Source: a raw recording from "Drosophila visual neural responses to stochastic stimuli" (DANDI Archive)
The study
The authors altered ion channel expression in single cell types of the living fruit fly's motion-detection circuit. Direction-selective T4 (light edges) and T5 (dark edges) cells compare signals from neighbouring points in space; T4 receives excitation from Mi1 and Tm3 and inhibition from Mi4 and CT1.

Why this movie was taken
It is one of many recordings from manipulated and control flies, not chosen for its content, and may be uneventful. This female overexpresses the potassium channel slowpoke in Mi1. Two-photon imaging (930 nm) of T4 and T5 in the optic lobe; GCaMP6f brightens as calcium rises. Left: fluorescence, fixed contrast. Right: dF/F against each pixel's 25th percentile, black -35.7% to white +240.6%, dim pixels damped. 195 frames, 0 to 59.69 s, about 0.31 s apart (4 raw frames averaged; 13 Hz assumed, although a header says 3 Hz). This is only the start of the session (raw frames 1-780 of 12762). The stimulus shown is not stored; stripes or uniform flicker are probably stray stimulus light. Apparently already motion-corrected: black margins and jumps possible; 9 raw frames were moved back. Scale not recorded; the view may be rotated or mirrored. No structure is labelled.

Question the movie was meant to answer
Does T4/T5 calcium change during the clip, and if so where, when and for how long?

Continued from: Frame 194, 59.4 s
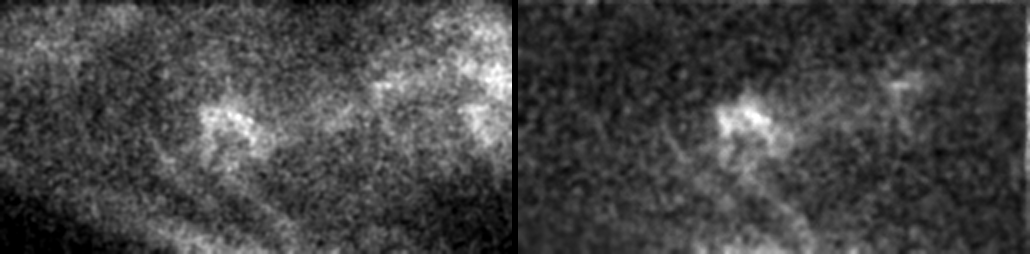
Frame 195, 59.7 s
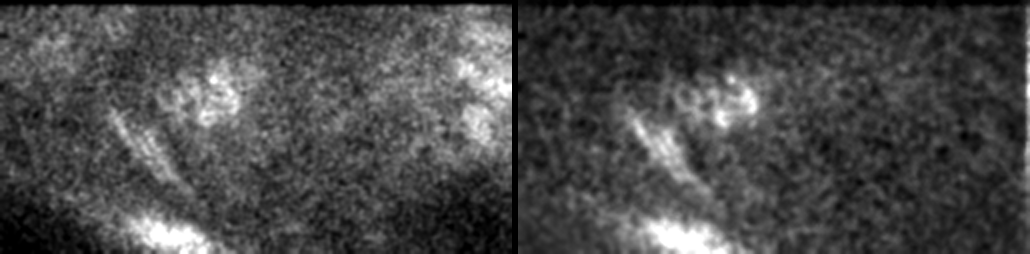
T4 and/or T5 activity is still travelling away from the bright end as the clip stops, now in three places at once. The arched group of 59.4 s has given way to a patchy cluster farther along, with a weaker part ahead of it. Beside it, a bundle of thin, parallel neurites, barely visible before, lights up along its length, running obliquely toward the margin. The marginal lift I called uncertain is now among the strongest signals, in fluorescence too, and its peak has moved the same way. The bright end moves only slightly, so tissue shift is a poor explanation.

The bundle probably carries neurites of neighbouring columns, perhaps linking the inner arbors with the marginal zone. Two compartments of the same cells could then be active together, though no continuous connection is visible. The group near the bright end has faded.

The clip thus holds three strong travelling episodes, from about 10.8, 32.9 and 58.8 s, with weaker ones from about 22.2 and 45.5 s between them. The last is cut off, so its duration is unknown. Without a matched comparison, slowpoke's effect remains untested.

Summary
T4 and T5 cells compare light signals from neighbouring points in space. When an edge moves in the preferred direction they depolarize, calcium enters, and GCaMP6f brightens. Because they are retinotopic, a passing edge should recruit neighbouring cells in sequence. The cells here were mostly near resting calcium, interrupted by five travelling episodes. At about 10.8-12.9 s, neurites in the middle of the neuropil and along its margin lit up in steps, strongly, travelling away from the neuropil's bright end. A weaker wave went the same way at 22.2-24.0 s. At 32.9-34.8 s strong activity travelled the opposite way, clearing by 36.0 s, and a weaker wave followed that direction at 45.5-47.1 s. From about 58.8 s strong activity again moved away from the bright end, until the clip stopped at 59.7 s. Each inner group was usually bright for 0.3-0.6 s, so calcium cleared quickly and neighbours took over. A broad weak lift opened the clip (0.3-1.2 s). Brief rises beside the bright end at 16.9, 19.1-19.4, 38.2 and 40.0 s, and a small patch at 48.9 s, are less certain. Changes around 27-28 s were mainly brain movement.

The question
Yes, T4/T5 calcium changes, clearly in three strong episodes (10.8-12.9, 32.9-34.8 and 58.8-59.7 s) and more weakly in two others (22.2-24.0 and 45.5-47.1 s). They involved compact groups in the middle of the neuropil, thin neurites and, in the strong episodes, the neuropil margin. Each complete episode lasted about 2-3 s; the last is cut off. Other flies' recordings, manipulated and control, respond at much the same times, so a shared visual stimulus probably drives these episodes. The other brief rises could partly be focal change. The movie does not separate T4 from T5, name layers or show the stimulus. Control recordings reach larger dF/F, but background, contrast and imaging plane differ between flies, so this cannot show what extra slowpoke in Mi1 did.

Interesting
1. Activity crossed overlapping tissue in opposite directions: away from the bright end at 11, 22 and 59 s, toward it at 33 and 46 s. At least four of five other flies also reverse between about 11 and 33 s. Edges moving in opposite directions may have recruited different direction-tuned subtypes, which project to separate lobula plate layers (PMC5582866). I am fairly sure of the reversal, unsure of the subtypes. Aligning the stimulus record and imaging subtype-specific lines would test this.

2. Strong and weak episodes alternate. The weak ones might be another edge polarity or a direction that few of the imaged cells prefer; if they were light edges, weaker Mi1 drive to T4 could contribute, but that is a guess. The stimulus log, with T4-only and T5-only imaging in matched controls, would test it.

3. Inner clusters and the margin were active together, and at 59.7 s a bundle of parallel neurites ran between them. These could be compartments of the same cells, or T4 and T5 separately. The co-activity is clear; the continuity is a guess. Sparse labelling and volumetric imaging would distinguish them.

4. The densely labelled bright end showed no convincing calcium rise, even while nearby neurites responded. It may be an unstimulated part of the visual field, another compartment, or cells whose high resting fluorescence masks small rises. I am moderately sure of the silence, because movement and the image border affect this region. Receptive-field mapping with a larger view would test it.

